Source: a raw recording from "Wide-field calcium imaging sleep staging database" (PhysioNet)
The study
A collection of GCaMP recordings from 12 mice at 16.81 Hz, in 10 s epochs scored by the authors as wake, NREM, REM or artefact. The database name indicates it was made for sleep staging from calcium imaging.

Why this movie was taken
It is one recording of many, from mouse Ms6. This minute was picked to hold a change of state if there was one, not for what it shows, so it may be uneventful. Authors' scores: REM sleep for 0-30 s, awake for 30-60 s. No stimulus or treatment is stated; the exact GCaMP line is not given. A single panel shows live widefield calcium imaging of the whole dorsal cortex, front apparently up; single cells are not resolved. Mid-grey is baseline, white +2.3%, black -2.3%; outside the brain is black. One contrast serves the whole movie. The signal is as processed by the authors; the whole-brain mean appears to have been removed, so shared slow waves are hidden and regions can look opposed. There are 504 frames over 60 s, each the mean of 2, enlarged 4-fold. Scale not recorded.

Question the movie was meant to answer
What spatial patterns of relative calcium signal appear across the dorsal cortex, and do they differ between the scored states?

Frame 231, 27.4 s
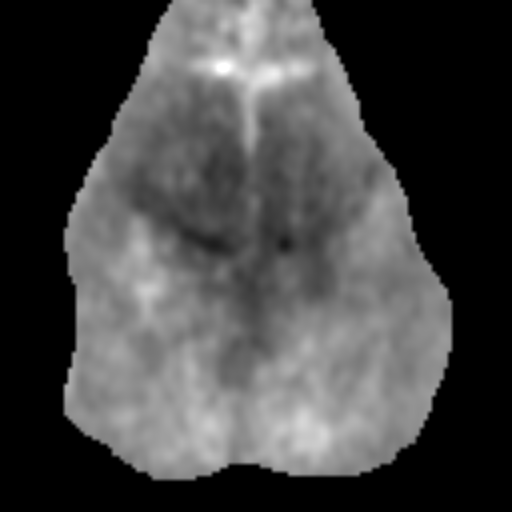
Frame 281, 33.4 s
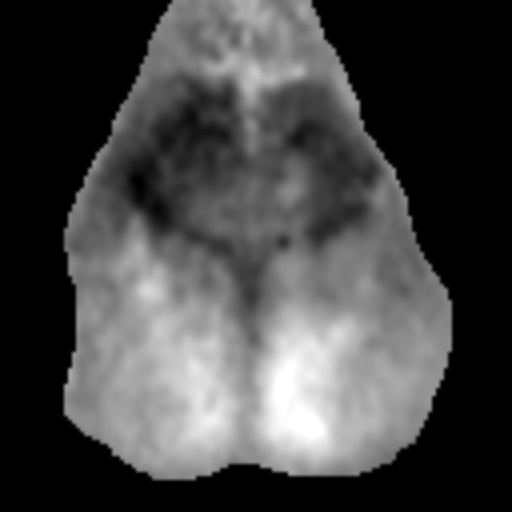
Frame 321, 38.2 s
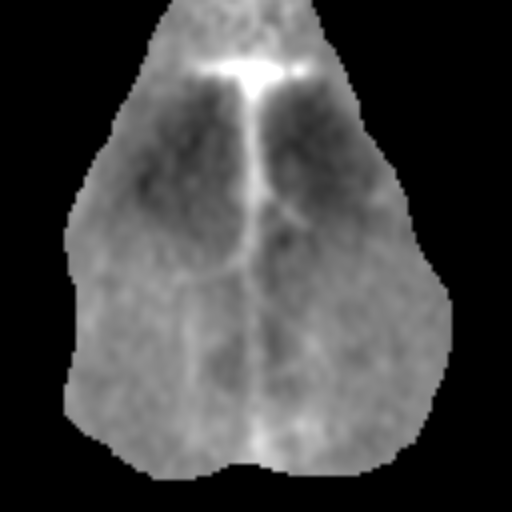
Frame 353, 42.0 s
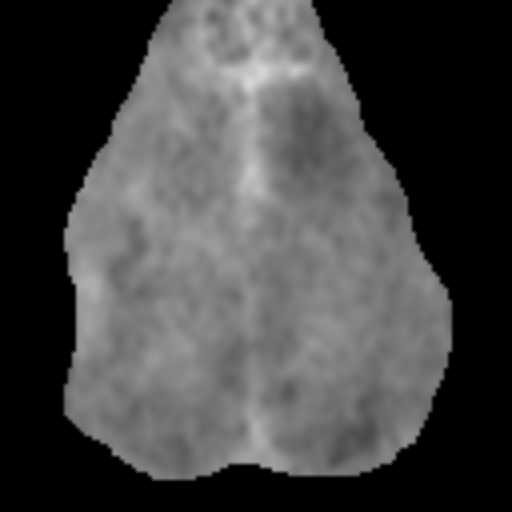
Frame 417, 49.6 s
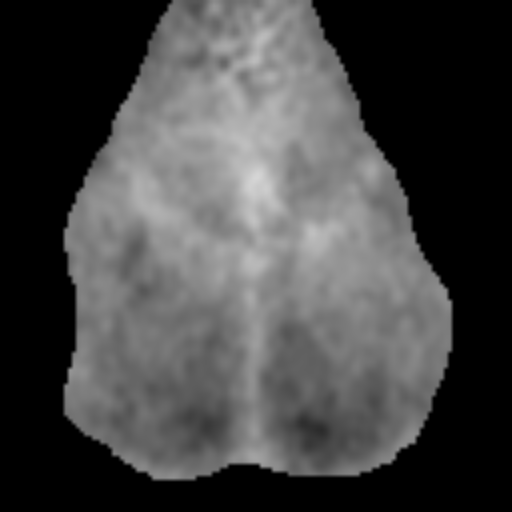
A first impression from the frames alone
The frontal low survives after the suture-like bands and lateral focus have faded, so it is a separable component. Seen: at 38.2-39.2 s the oblique bands and lateral somatosensory focus are almost gone, yet two rounded frontal lows remain strong on both sides and a bilateral parietal or visual rise accompanies them at 39.2 s. Through REM and at 33-36 s, bands and frontal low appeared together. Inference: at least two processes overlap. One is a slow offset carrying bands and foci; the other is a cortical frontal-posterior opposition that may be neural. This short window, with the offset near zero, may be the cleanest view of the cortical pattern in the minute, and it argues against explaining everything by one fixed map.

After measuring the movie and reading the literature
Frontal dimming outlasts skull-line pattern at one awakening
In one of two awakenings from REM sleep filmed in the same mouse, relative dimming of the frontal cortex lasted about 2.5 to 6 seconds longer than a fixed pattern of lines, so one fixed map does not describe that minute, but whether the lingering dimming is nerve-cell or blood-vessel signal is untested.

What could not be tested comes first: these files hold no haemoglobin, movement or EMG signal, and the whole-brain mean appears to have been removed. The cause of what follows is therefore open.

In 1 of 2 awakenings from REM sleep in this mouse, the frontal dimming outlasted the line pattern. The epoch is scored awake from 30 s, but the REM-like map held to about 36-37 s. The lateral focus then halved by 38.0 s and the lines by 38.2-39.9 s, while frontal cortex halved at 41 s on the left and near 45.6 s on the right, in all 16 measurement settings. Around 39.8 s the left frontal low was at 98% of its REM strength with the left lines at 25%; the right was at 179% with 35%. The frontal signal lay 0.79% below what the lines predicted; no block outside the transition fell below -0.34%. The first reader overstated one detail: at 38-39 s the lines were still near half strength, and the low stands alone only at 39.8-41.3 s.

The other awakening speaks against a rule. In Ms6_fc5 the frontal low ended first, outlasting the lines in 0 of 16 settings, and one map would suffice by the residual test. A fixed front-to-back delay is thus excluded; a variable one is not.

For this minute, one fixed map fails. The lines and focus keep one fine texture that simply reverses sign by late wake (r -0.98), probably a slow vascular or optical offset (inference). A front-back opposition also swings by about 1% in half a second, with the shape of REM events (r 0.82-0.84), a speed that suggests neural activity (inference), though the swings are mainly parietal rises.

The sustained frontal low remains undecided. Sinus and side veins brighten to their maximum in the same window, the residual map joins them to the frontal lows and still resembles the slow map (0.46), residuals were already negative from 33 s, and allowing for local sinus contrast shrinks the effect to -0.57%. Against simple light spread, the low is deepest well away from the sinus. Uniform mean subtraction cannot produce the dissociation, as it survives against lateral cortex; per-pixel regression is untested.

Motor suppression with posterior activity in REM is published with similar imaging (PMC9653484), rapid haemoglobin reversal on waking in PMC7758068, and front-back blood volume differences in PMC13408869. What is left as new is the order of fading in a single event, reversed in its one replicate. It is a modest caution against reading the map as one pattern.

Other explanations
(a) One fixed map, one amplitude. For: band-frontal r 0.86-0.92 in both awakenings; sufficient for fc5 by the residual test. Against, in the main movie: residual -0.79% with other blocks no lower than -0.34, and 16/16 timing settings. About 5% for this minute.

(b) One slow vascular process releasing region by region. For: ordered half-times in the main movie, residual partly like the slow map (0.46), posterior fine texture fading before frontal (0.52 against 1.08 at 36-40 s). Against: the order is reversed in fc5, so a fixed delay fails; a variable one is not excluded. About 15-20%.

(c) Frontal low in the window is itself vascular (vessel narrowing, imperfect haemoglobin correction). For: residual and fourth SVD component join frontal lows to bright sinus and veins; frontal opposes sinus at r -0.81 with 1.2 s lag in the transition (few cycles); regressing local sinus contrast shrinks the residual from -0.79 to -0.57. Against: in REM the same pair correlates positively (+0.75), raw sinus and T-bar as regressors do not shrink it (-1.06). About 50% for the sustained part.

(d) Light spread from the bright sinus. Against: pixels near it get brighter, not darker; the low is deepest about 16 px from the midline, and reaches 28 px. Unlikely.

(e) Mean removal. A spatially uniform subtraction cancels in frontal minus lateral, and the dissociation stays. Per-pixel regression of the mean, if used, would not cancel exactly; untested.

(f) Movement on waking: untested.

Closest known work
Nearest: PMC9653484 (Nat Commun 2022; opened, passages). Same: widefield calcium in sleeping mice with global signal removal by regression; motor cortex suppressed and retrosplenial and visual cortex more active in REM, motor more active in wake, organised front to back. Differs: the passages read centre on NREM-to-REM; none describes a frontal low outlasting another pattern at awakening.

PMC7758068 (eLife 2020; opened, passages). Same: REM-to-wake gives the largest haemoglobin change, reversing within seconds (Fig. 4E by text). Differs: haemoglobin in small windows; no frontal-posterior map seen.

PMC13408869 (Commun Biol 2026; opened, passages). Same: blood volume in sleep splits into anterior and posterior groups; the REM rise starts posteriorly and reaches the front about 15 s later; prompt return on waking. Differs: not GCaMP; no regional order at awakening in the passages read. It makes rival (b) plausible.

PMC4922613 (abstract only): local plus global haemodynamic components in awake visual cortex.

Left as new: only this one event's order of fading, which its one replicate reverses.

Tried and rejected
Rejected as causes: repeated frames and saturation; filter scale; choice of parietal reference; smoothing and baseline choice (16 settings); light spread from the sinus; a fixed regional delay (fc5 reversed).

Claim dropped on rechecking: that fc5 also proves two components. Its timing differs, but its residual is within the range of other blocks.

Not decisive: REM fast modes explain 44-51% of the window residual; sinus-frontal correlation changes sign between REM and waking; SVD components are mixed by orthogonality. Blocks overlap, so their SD is descriptive, not a p-value. Masks were drawn on the main movie and fc4 lies slightly differently.

Projection, averaging, excerpting: averaging 2 frames only limits timing to about 0.12 s. A 60 s excerpt cannot show whether the low is usual, and zero is the authors' baseline, so absolute signs are not physiological. Widefield light sums depth.

